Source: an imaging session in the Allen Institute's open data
# A motor cortex neuron that at first fired hardest after the water had come

A mouse could earn water by making one neuron in its motor cortex active. For a minute the neuron was nearly silent and the mouse got nothing. Then it burst, the spout arrived, and the mouse drank. The neuron went on bursting for another 38 seconds, although no more water could be had and the next trial could not start until it stopped.

For the next few minutes most rewards were followed by a burst larger than the one that had earned them. These late bursts then shrank, and the activity that did earn water never grew. This session shows no lasting learning. It does show how strongly activity in upper motor cortex is organised around a drink: a broad surge before the water, a relay of individual cells during and after licking, and a lull that is still there when the next trial begins. The chosen neuron took part in that pattern twice, with different companions each time.

## The circuit and the task

Layer 2/3 of primary motor cortex contains excitatory pyramidal cells that combine input from sensory cortex, thalamus and one another. They pass the result to deeper cells that project out of the cortex. A brain-computer interface gives one such cell a consequence that the experimenter knows exactly, and so asks whether reward can single it out from its network.

Here 23 hand-picked cells were followed about 125 µm below the surface, at 19 images per second, in a head-fixed, six-month-old female mouse. Her excitatory neurons made the calcium indicator GCaMP6s. Activity is given as ΔF/F, the fractional rise in fluorescence, so that 1 means a doubling. A "burst" is a distinct calcium transient peaking above 1, which probably reflects several spikes.

About four minutes of rest preceded 123 trials lasting 30 minutes in all. Each trial began with a tone. Whenever one cell, the conditioned neuron, rose above about 0.4 ΔF/F, a spout stepped toward the mouth, faster for brighter signals. Nine steps, about 6 mm, within ten seconds let the mouse lick for water. After a pause of several seconds, the next trial waited until the neuron had been quiet for half a second. The mouse's training history is not recorded, but she typically licked within a tenth of a second of the spout's arrival, which suggests she knew the apparatus.

The rig was set up for light stimulation and issued a blue-light command, typically lasting 2.5 seconds, in every pause. Whether light reached the mouse is not recorded, nor is the content of earlier injections into her brain.

In published work with this task, mice improve over tens of trials. The conditioned neuron's response roughly doubles by trial 40, while most other cells change little (Daie and colleagues, 2026, preprint). Everything measured below comes from one session in one mouse.

## 1. The conditioned neuron flared for four minutes, then returned to its resting level

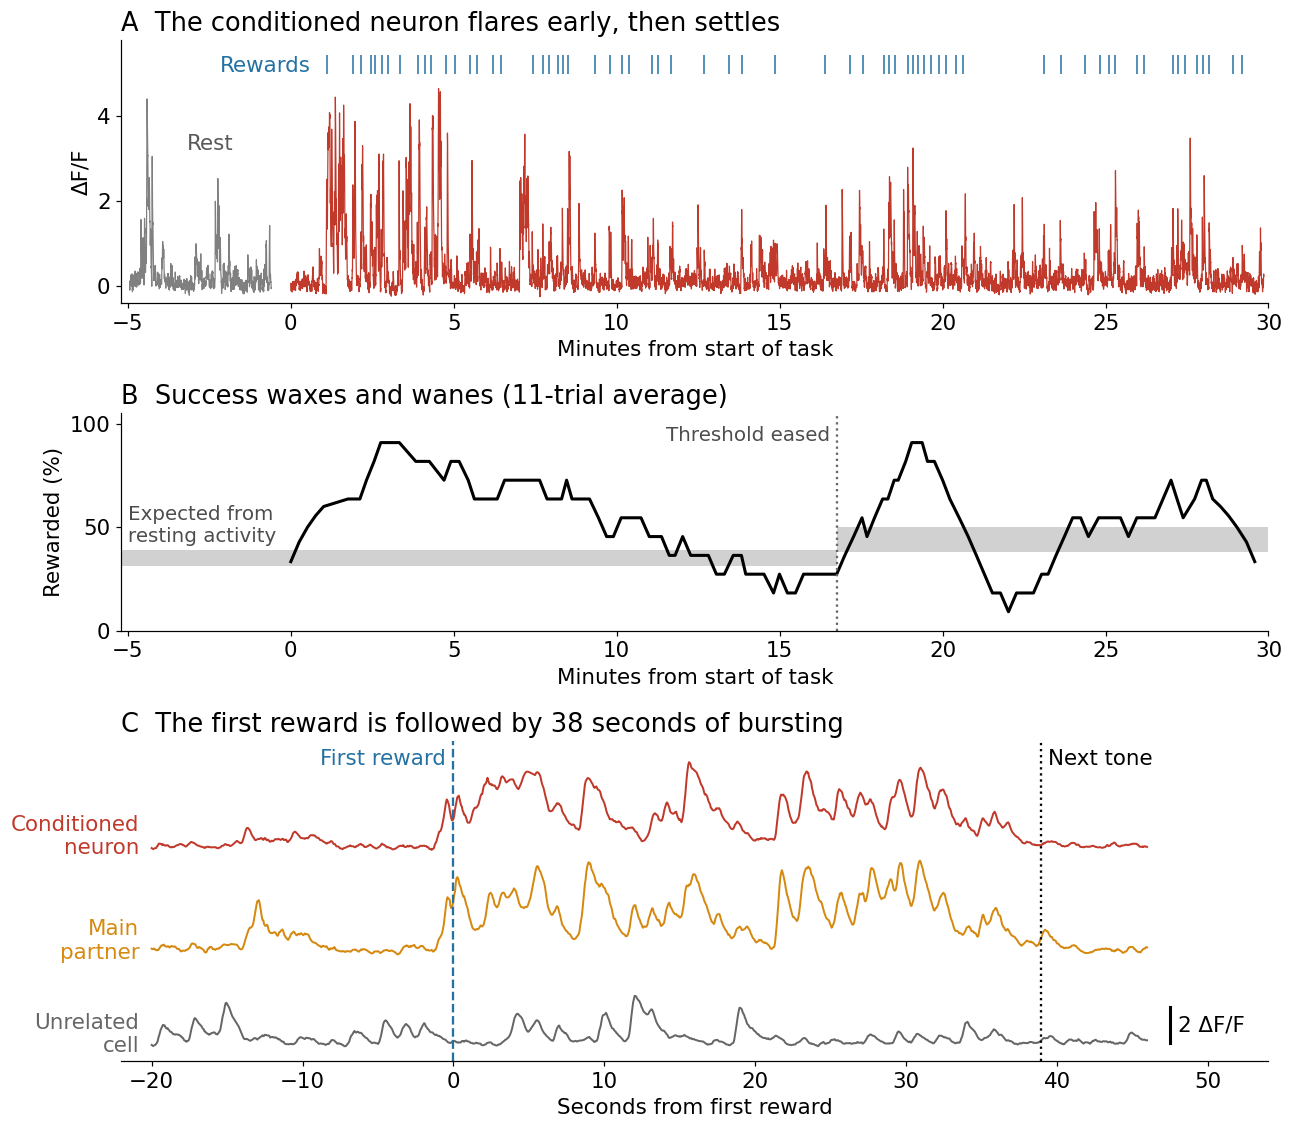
At rest the neuron spent 8% of its time above 1 ΔF/F. Between the first and fifth minutes of the task that rose to 36%. For the remaining 25 minutes it was 7%. Its mean activity in the three periods was 0.29, 0.96 and 0.27.

Success rose with the flare. After four failures the mouse won 13 of the next 14 trials. A session stopped there would have looked like very fast learning. But success in the three thirds of the session was 66%, 46% and 46%, and rewards came no sooner with practice (median 4.3 seconds after the tone). Overall, 65 of 123 trials were rewarded, or 53%.

The neuron's resting activity, played through the same spout rule, would have won 31–39% of trials. From about trial 67 the threshold was slightly easier, raising that to 38–50%. The rest period is too short to show that the mouse did reliably better (p = 0.2 or more).

Over stretches of about ten trials, success waxed and waned more than in shuffled trial orders (p about 0.01). A stretch of 7 wins in 26 trials was followed, soon after the threshold was eased, by 12 in 13, and then by 2 in 14.

Fading of the image does not explain the decline. The neuron's baseline brightness ended at 97% of its starting value, and it still reached 3.5 ΔF/F in the last minutes.

The swings suggest that the mouse drifted in and out of a state, perhaps a posture or a kind of movement, that engaged this cell. The first reward may have encouraged that state. It was not needed to produce it, since a shorter bout of bursting occurred at rest and another followed a failed trial.

## 2. The burst that faded was the one that earned nothing

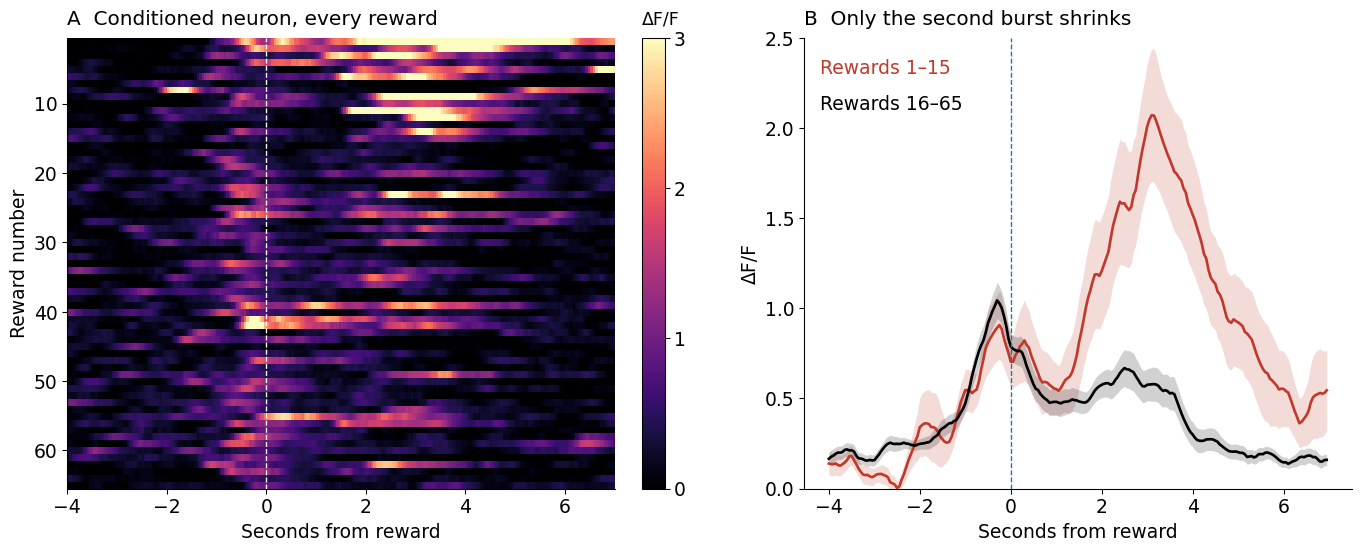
Around a reward the neuron's average activity had two peaks. The first came a quarter of a second before the water and drove the spout. On average, about five of the nine steps fell in the final second. The second peak came about three seconds after the water, when the spout no longer responded.

Over the first 15 rewards, activity two to four seconds after the water averaged 1.70 ΔF/F, more than twice the 0.72 in the second before it. Over the remaining 50 rewards the late activity fell to 0.56, below the early activity, which stayed at 0.83. The dividing line was chosen by eye. The drop came as the flare ended, with no further decline afterwards (rank correlation −0.04). Some of the first peak's steadiness is built in, because a trial ends as soon as the neuron has done enough. Both early and late in the session, the late activity was about twice the neuron's average at the time.

The neuron did not concentrate its firing where it paid. The spout was responsive for half of the session, yet only 38 of the neuron's 119 bursts began then. The rules contribute to this, since trials start in quiet moments and end on a rise in activity. The surplus firing was costly: from trial 5 to trial 26, waiting for the neuron to fall silent took 100 of 381 seconds.

Daie and colleagues found that lingering activity after reward lengthens the wait between trials as mice learn. Here the lingering activity was largest at the outset and then shrank. One guess is that the day's first rewards provoke a vigorous reaction that habituates. Another is that the mouse dropped a movement that delayed her next drink. The data cannot separate these.

## 3. Rewards were won on a broad surge, with a few cells bursting at a time

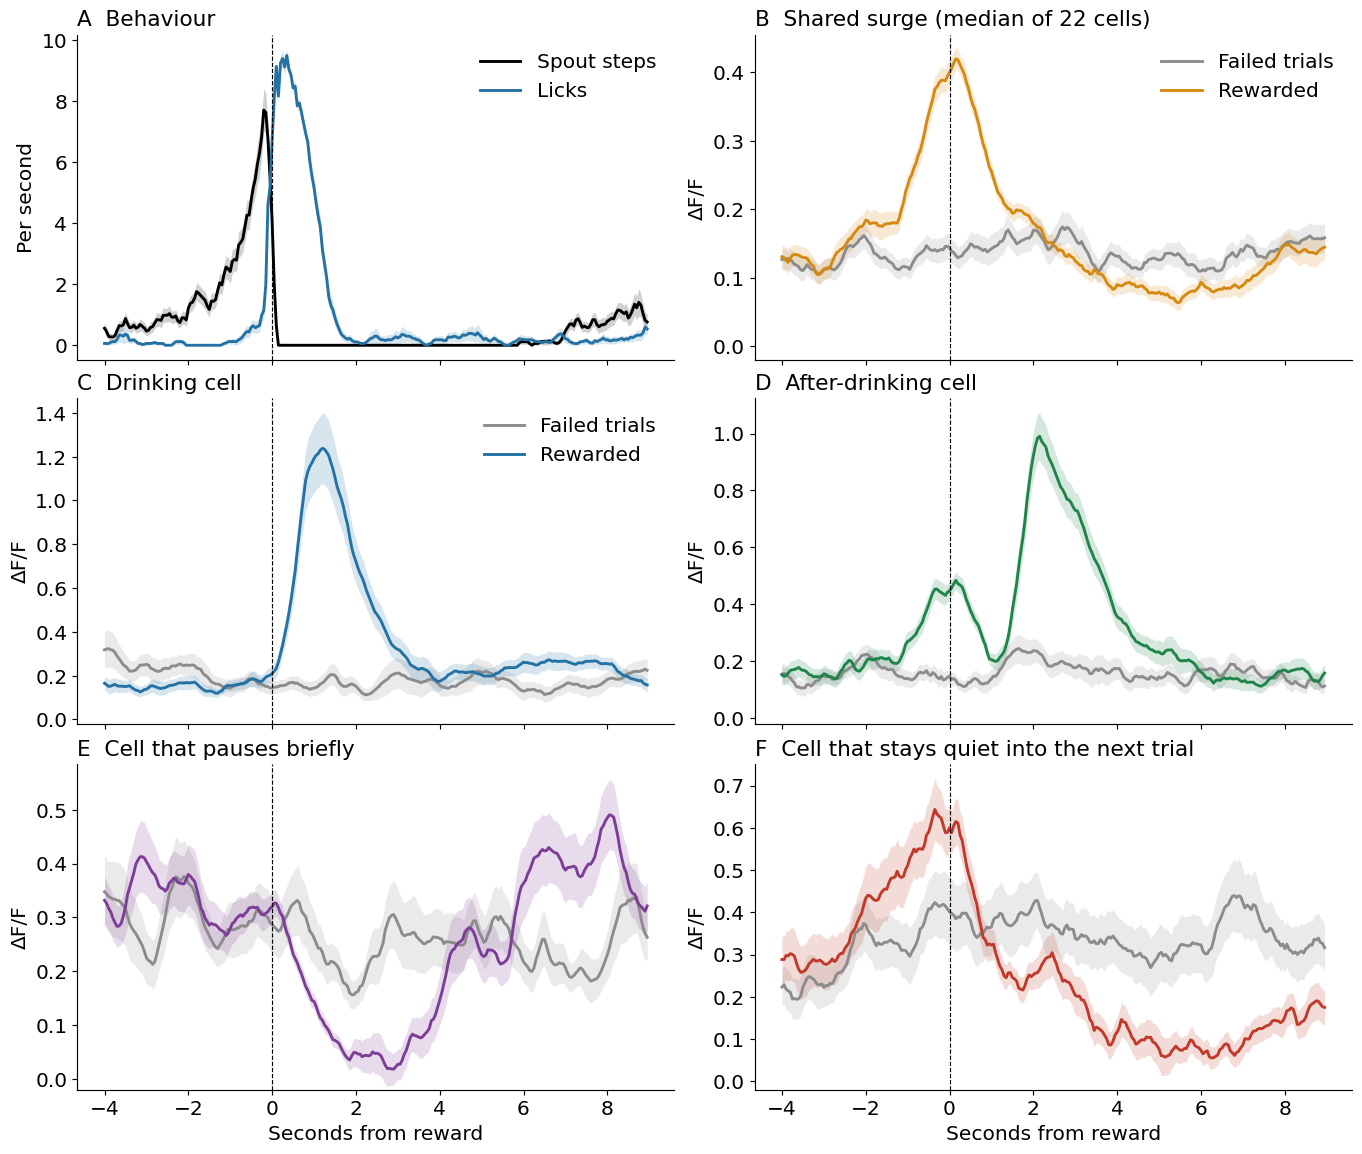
The figure follows the circuit through a reward. Grey traces show failed trials, aligned so that the pause between trials begins at the same point. Shading is the standard error.

In the second before the water, 18 of the other 22 cells were reliably brighter than their session average, typically by about 0.2 ΔF/F. The most active cell of all doubled its activity. This surge reached half its height 0.7 seconds before reward, and the conditioned neuron did so at 0.8 seconds, too close to say that it led.

The surge looks more widespread than the firing probably was. Each cell's signal includes light from the surrounding mesh of axons and dendrites, the neuropil. Between five and twelve of the 22 still stood out, depending on how much of the signal common to all cells is treated as background. On an average reward, 3.5 of the 22 began a burst, against 1.7 in a random interval of equal length. A small, changing group of cells seems to fire on top of a general rise in the tissue.

The brain also moved. It shifted sideways by about 2.5 µm around the reward, and one otherwise quiet cell dimmed sharply as the spout arrived. That dimming began about half a second later than the surge. Motion, measured only about once a second, could account for 20–40% of the surge.

The background matters because the interface could not tell it from spikes. By a rough estimate, the shared signal and imaging noise together would have supplied four or five of the nine steps on rewarded trials, but completed only about 8% of those trials. The neuron's own activity was usually needed, but the spout was an impure report of it.

Part of the surge is built in, because rewards pick out moments when the conditioned neuron is bright. Its bursts at rest or late in a pause, with no spout approaching, came with a shared rise about half as large as during trials. The remainder may reflect a movement, such as bracing or reaching toward the spout. Movement-related activity is widespread in the mouse brain and is especially strong in motor regions (Wang and colleagues, 2025). No body movements other than licks could be checked here.

## 4. A relay of cells outlasted the licking

Drinking was brief and regular, typically ten licks in 1.1 seconds. The cortical response ran several times longer, and different cells took it up in turn.

First came a drinking cell that had ignored the surge. It burst on 29 of the 65 rewards, starting a median of 0.7 seconds after the water. Meanwhile a normally busy cell fell almost silent, dropping from its average of 0.26 ΔF/F to 0.06 between two and four seconds. Its activity then returned.

About half a second after the last lick, an after-drinking cell switched on. It burst on 38 of the 65 rewards (58%), where chance would give 8%. Its timing was tight: the median onset was 1.75 seconds after the water, and half of all onsets fell between 1.55 and 1.92 seconds. A second after-drinking cell followed less punctually, at about 2.3 seconds, on 40 rewards. The conditioned neuron's late burst began at about 2.2 seconds, on 24 rewards, and so belongs to this last stage.

The first after-drinking cell kept time with the reward, and longer licking bouts did not delay it. After 14 dry bouts on failed trials it averaged 0.08 ΔF/F, against 0.72 after rewards. Most of those bouts were only one or two licks, so it may need either the water or a full bout of licking. Its response held up while the conditioned neuron's late burst shrank (0.74 over the first 15 rewards, 0.71 afterwards). The whole relay did not simply habituate.

The blue-light command came 2.2 seconds after each reward, close to the late bursts. But the first after-drinking cell started before it, and the same command after failed trials changed no cell significantly. Light alone does not explain the relay.

One plausible reading is a chain of actions: lick, swallow, wipe the mouth or settle the paws. Each would recruit its own cells, while local inhibition or a loss of input quiets others. A signal about reward itself could look the same.

## 5. The last reward was still visible when the next trial began

After the relay, the circuit went quiet. Between 4 and 6.5 seconds after the water, 13 of the 23 cells were reliably below their average, and mean activity was down by a third. Much of this lull was shared, but at least four cells fell further than the common signal predicted.

Two of them showed it most clearly. The next tone came a median of seven seconds after a reward. Just before it, both averaged 0.06 ΔF/F if the previous trial had been rewarded, and 0.37 and 0.32 if it had failed. Their levels after failure were close to their usual ones, so the difference looks more like quieting by reward than a response to error. The two were closely correlated (0.78) and might be parts of one neuron.

Leaving out the conditioned neuron, activity before the tone identified the previous outcome on 70% of held-out trials. Shuffled outcomes rarely exceeded 57%. The effect on behaviour was uncertain: the mouse won 60% of trials after a success and 46% after a failure (p = 0.15).

In other work, layer 2/3 cells of mouse motor cortex report the outcome of a movement, and deeper cells carry a trace of it into the next trial (Levy and colleagues, 2020). The lull here could supply such a trace. It could equally reflect a mouse that sits still after drinking, with the spout still at her mouth, and fidgets after failing.

## 6. The conditioned neuron kept its old partners, but its two bursts had different company

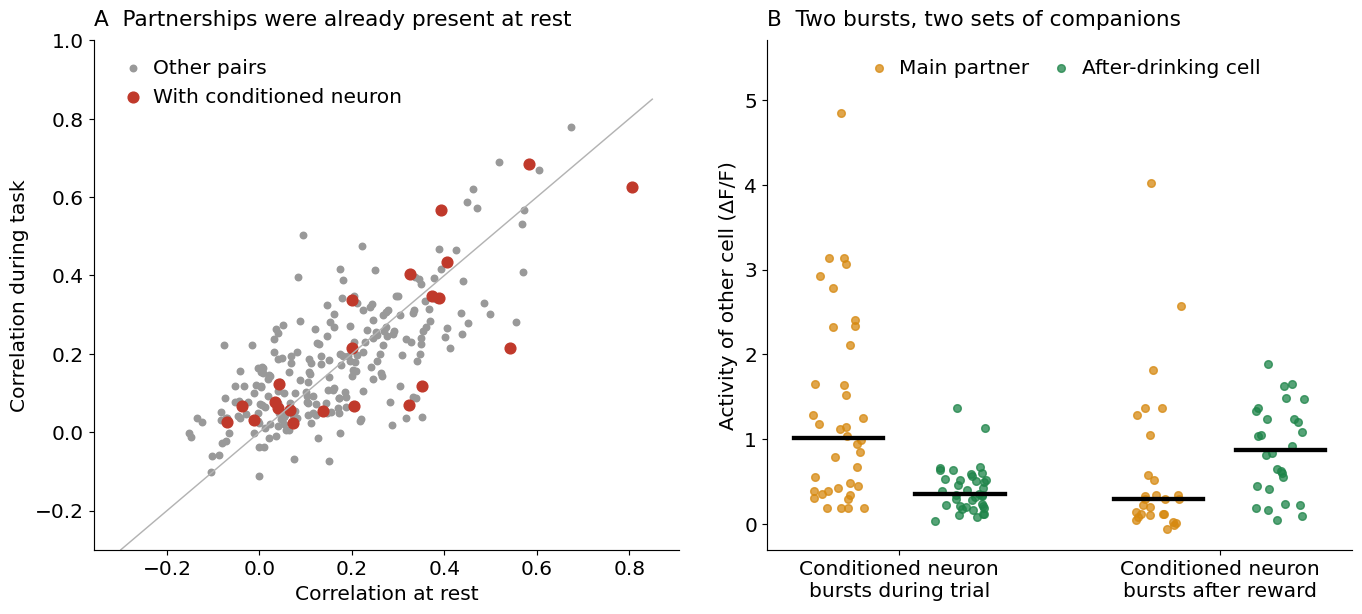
Cells that were active together at rest were active together in the task. Across all 253 pairs, resting correlations predicted task correlations with a coefficient of 0.73, or 0.61 without the common signal. Shuffling cell identities never gave more than 0.34.

The typical pair was weakly correlated, at 0.15 in both conditions. The conditioned neuron's correlation with its closest partner at rest loosened from 0.81 to 0.63, while that with its main partner in the task tightened from 0.58 to 0.69. That main partner had no control over the spout, yet it followed the whole course of the flare. It matched the 38-second episode almost burst for burst, averaged 0.90 ΔF/F in minutes one to five, and then fell to 0.28. Relationships measured at rest were enough to predict the conditioned neuron's task activity from the other 22 cells, with a correlation of 0.69.

The partnership depended on the moment. When the conditioned neuron burst during a trial, its main partner stood at a median of 1.02 ΔF/F and the first after-drinking cell at 0.35. When it burst one to five seconds after a reward, the order reversed, to 0.29 and 0.88 (both changes p < 0.001). This was more than shared timing: at the same delays after rewards with no late burst, the after-drinking cell stood at only 0.44. Nor can the main partner's signal be mere stray light from the conditioned neuron, whose bursts were larger after reward.

The conditioned neuron may receive two streams of input, one active as the spout approaches and one after drinking. The early flare recruited an existing group of cells and did not isolate one of them. Correlations cannot say whether those cells excite one another or share a source elsewhere.

## 7. Bursts were sparse, and the tone recruited little

The median cell produced 2.6 bursts per minute in the task and 1.6 at rest, and 19 of the 23 burst more often in the task. A typical burst peaked at 1.7 ΔF/F and stayed above half height for 1.2 seconds. The median cell was above 1 ΔF/F only 5% of the time. Since these cells were chosen by hand, an unselected sample would probably be quieter still.

One cell went sharply the other way, from 2.3 bursts per minute at rest to 0.3 in the task. It was also the cell that dimmed as the spout arrived, so a change of focus may contribute.

The start of a trial, with its tone and retreating spout, had little effect. About a third of the cells changed, most of them brightening, but none by much more than 0.1 ΔF/F. The conditioned neuron's average change in the first second was close to zero. Experimenters in this task deliberately choose cells with weak responses to the tone, and this one had no prompt response over the session as a whole.

## What this session suggests

The conditioned neuron behaved as a member of an existing motor circuit. It rose with its usual partners, fired again in the aftermath of drinking, and ended the session no more active than at rest.

Why reward failed to strengthen it for long is a matter of guesswork. One possibility is poor feedback. Imaging noise could move the spout two to six steps in ten seconds, depending on background brightness, and failed trials averaged five, so many steps said little about the neuron. Another is that winning half the trials was enough for this mouse. The blue light could also have interfered, since no trial lacked the command. Whatever the cause, a rise in a conditioned neuron's average activity is not sufficient evidence of learned control. Here the most striking rise was short-lived, was shared with other cells, and peaked after the reward had been delivered.

